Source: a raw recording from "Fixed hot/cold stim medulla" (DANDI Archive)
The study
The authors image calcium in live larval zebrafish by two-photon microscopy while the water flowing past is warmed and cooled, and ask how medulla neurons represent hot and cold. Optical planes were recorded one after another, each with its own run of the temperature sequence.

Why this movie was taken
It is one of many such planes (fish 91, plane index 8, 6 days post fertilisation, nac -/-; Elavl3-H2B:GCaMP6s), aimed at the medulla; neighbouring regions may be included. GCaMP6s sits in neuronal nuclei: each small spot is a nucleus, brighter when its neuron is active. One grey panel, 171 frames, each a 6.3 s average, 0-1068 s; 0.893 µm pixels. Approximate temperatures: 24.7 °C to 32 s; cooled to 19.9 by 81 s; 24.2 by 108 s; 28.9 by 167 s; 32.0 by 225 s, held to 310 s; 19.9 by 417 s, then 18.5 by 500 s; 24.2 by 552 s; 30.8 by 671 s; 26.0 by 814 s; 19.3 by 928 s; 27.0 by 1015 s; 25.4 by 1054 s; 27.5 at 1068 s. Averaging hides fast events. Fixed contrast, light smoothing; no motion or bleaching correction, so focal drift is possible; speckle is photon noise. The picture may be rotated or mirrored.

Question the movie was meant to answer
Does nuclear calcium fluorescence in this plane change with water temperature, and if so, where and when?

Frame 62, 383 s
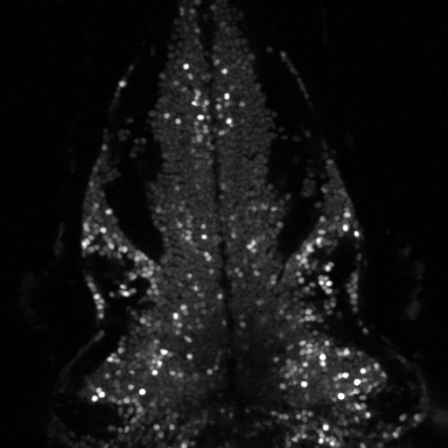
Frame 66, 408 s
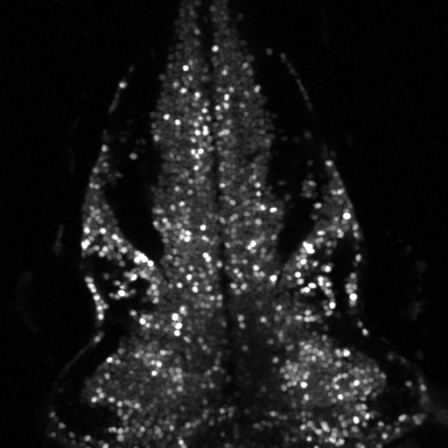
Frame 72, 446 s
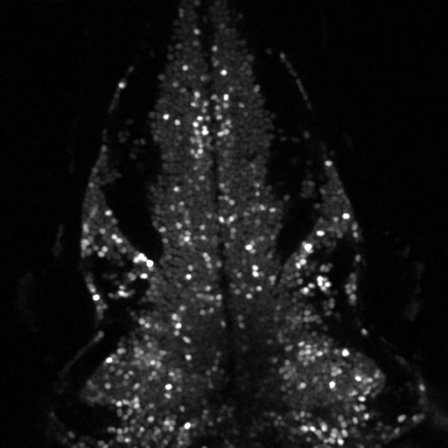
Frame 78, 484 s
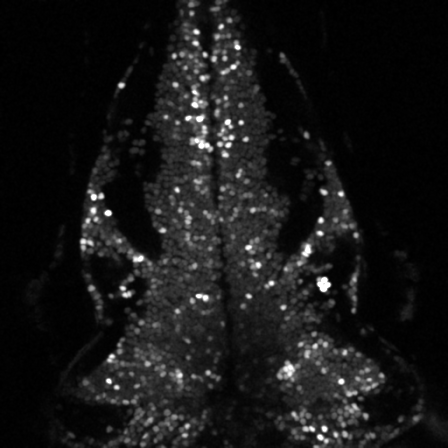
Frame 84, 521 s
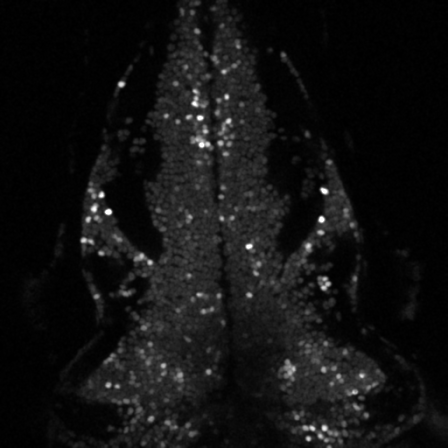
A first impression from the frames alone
A few neurons may signal release from heat: they light at the start of cooling from 31-32 °C and not in deep cold. Frames: at 333 s, early in cooling from 32 °C, an isolated nucleus in this column is bright, with a weaker one further toward the lobes. At 785-792 s, early in cooling from about 31 °C, nuclei at the same two positions are bright again, the first far above its neighbours, together with another very bright nucleus still nearer the lobe. By 823-854 s they are dimmer although the water is cooler. No equally prominent cells occupy these positions in the cold bursts at 75, 408 or 911 s. The notes describe early recruits as part of a general build-up and do not single these out. Inference: these may be heat-off or warm-range cooling neurons, separate from the roughly 21 °C population. The plane at 333 s resembles that at 785 s, so focus may select them.

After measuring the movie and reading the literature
One hindbrain neuron may favour cooling from warmth
In one zebrafish larva a single hindbrain neuron lit up in three of three coolings from water above 27 °C and in neither of two coolings from about 24.5 °C, but most of its bright spells came at other times and a second recording did not confirm the preference.

Two tests went against the idea. In the adjacent plane of the same fish, the only independent run that contains these nuclei, the preference for cooling from warmth was not significant (p=0.17). And nuclei with this pattern are no commoner than with shifted time windows in any of the five movies where that could be tested.

The sighting itself holds for two nuclei. A and D, at the same two positions, are bright early in both coolings from hot water. A is bright in 3 of 3 warm coolings, including one from 27.3 °C that the reader missed, and in 0 of 2 coolings from about 24.5 °C with the plane matched. Between 25.3 and 30.6 °C, 19 of 21 cooling frames exceed three-fold against 2 of 9 on warming.

The rest of the description fails. B, the brightest cell, and C also light in the coolings from 24.7 and 24.4 °C, so they look like ordinary early recruits. D lights in only 2 of 3 warm coolings, and much of its signal follows focus.

A is not tied to release from heat. Only 3 of its 9 bright episodes in plane 8 are warm coolings; others fall at rest at 12-18 s, on the 29 °C plateau, twice in the hot hold, at 854 s and, with uncertain identity, in deep cold. In plane 9, A lights in both well-matched warm coolings but is brightest for about 40 s at rest near 24.5-25.1 °C. The third warm cooling there has two poorly matched, dim frames; cold cooling cannot be tested. Plane 8 gives p=0.007, but A was chosen from about 750 nuclei because it looked this way.

Could processing have made it? Heat moves the plane, and brightness follows plane match (rho 0.58 overall, 0.30 in matched frames). Focus alone does not explain A, dim at a match of 0.84, and the cooling term survives regression on match (0.80 log units in plane 8, 0.35 in plane 9, no error estimate). Averaging 15 raw frames could blend brief bursts or movements, as in the smeared frames; it could not easily create sustained single-nucleus brightness lasting 20-40 s, but unaveraged data were not available to check. Fixed contrast and slight saturation are not the cause.

I read A as one irregularly active neuron with a possible warm-cooling bias (0.4). Coincident spontaneous or motor activity (0.35) is nearly as likely, then undirected tuning to a warm band (0.2). Mechanism is untested and no wider class is claimed. The nearest paper opened, on fly thermosensory neurons (PMC10624821), shows responses to temperature change largely independent of baseline. The record reports no cell types, and literature coverage here is thin.

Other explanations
1. Spontaneous or motor-related activity that happened to coincide: 0.35 for A, more likely than not for D. For: 6 of 9 (plane 8) and 2 of 4 (plane 9) bright episodes fall outside warm cooling; plane-9 shift test p=0.17; no excess of such cells over shifted windows. Against: all three plane-8 warm coolings and both well-matched plane-9 ones.
2. Tuning to a band of about 25-30 °C regardless of direction: 0.2. For: bright on the 29 °C plateau in both runs and at 24.5-25.1 °C in plane 9; warming frames >3 are 2 of 9 and 2 of 4. Against: dim on warming near 26 °C (150 s, F 1.4, c 0.77) and 27 °C (647 s, c 0.76). Slow nuclear GCaMP6s could hide a band response on fast warming.
3. Focus selection alone: 0.05 for A, which is dim at c 0.84 (866-885 s). For D it is a serious rival: F-c correlation is 0.52 in matched plane-8 frames and the stimulus term falls to 0.13.
4. Early recruits of the ordinary cooling population: fits B and C (both respond from 24.7 °C); not A or D in the 2 matched plane-8 cold coolings.

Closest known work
Nearest paper opened: PMC10624821 (passages only). Drosophila second-order thermosensory neurons fire transiently at the onset of heating or cooling, largely independent of baseline temperature. Same: central neurons driven by change. Differs: fly, fast steps, both directions. Left as new: a possible dependence on warm starting temperature, in one vertebrate nucleus, unproven.
PMC6209671 (opened, passages only): larval zebrafish function-to-EM methods; returned passages concern fixation, nothing on temperature coding.
PMC8456632 (abstract only, not opened): water temperature and larval zebrafish exploration; behaviour, no cells.
PMC4843090 (abstract only, not opened): review; insect cooling-excited and warming-excited receptors.
From memory, not found and not tested: heat ON and OFF types in larval zebrafish hindbrain (Haesemeyer et al. 2018); mouse dorsal-horn cold neurons reporting relative cooling (Ran et al. 2016).

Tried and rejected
1. Whole-frame registration: match fell to 0.4-0.5 in many frames, showing z change; replaced by local registration with a match score.
2. Population screen, high in both warm coolings and low in both cold ones: 3-9 nuclei in five movies against 0.2-0.9 expected from independence. Rejected: bright cells are bright in all epochs (rho mostly 0.8-0.9).
3. Shifted-window null: matched or exceeded by 44% of shifts in plane 8, 45% plane 9, 12% plane 10, 61% plane 2, 8% fish 88. No reliable excess. The screen does recover A. Fish 76 had too few matched nuclei (55).
4. Per-cell shift test: A p=0.007 plane 8, 0.17 plane 9; D p=0.088 and 0.043. None corrected for selection.
5. Plane 10 does not overlap plane 8 (c 0.16 or less).
6. My first draft gave the explanation 0.55; lowered to 0.4 after a check.

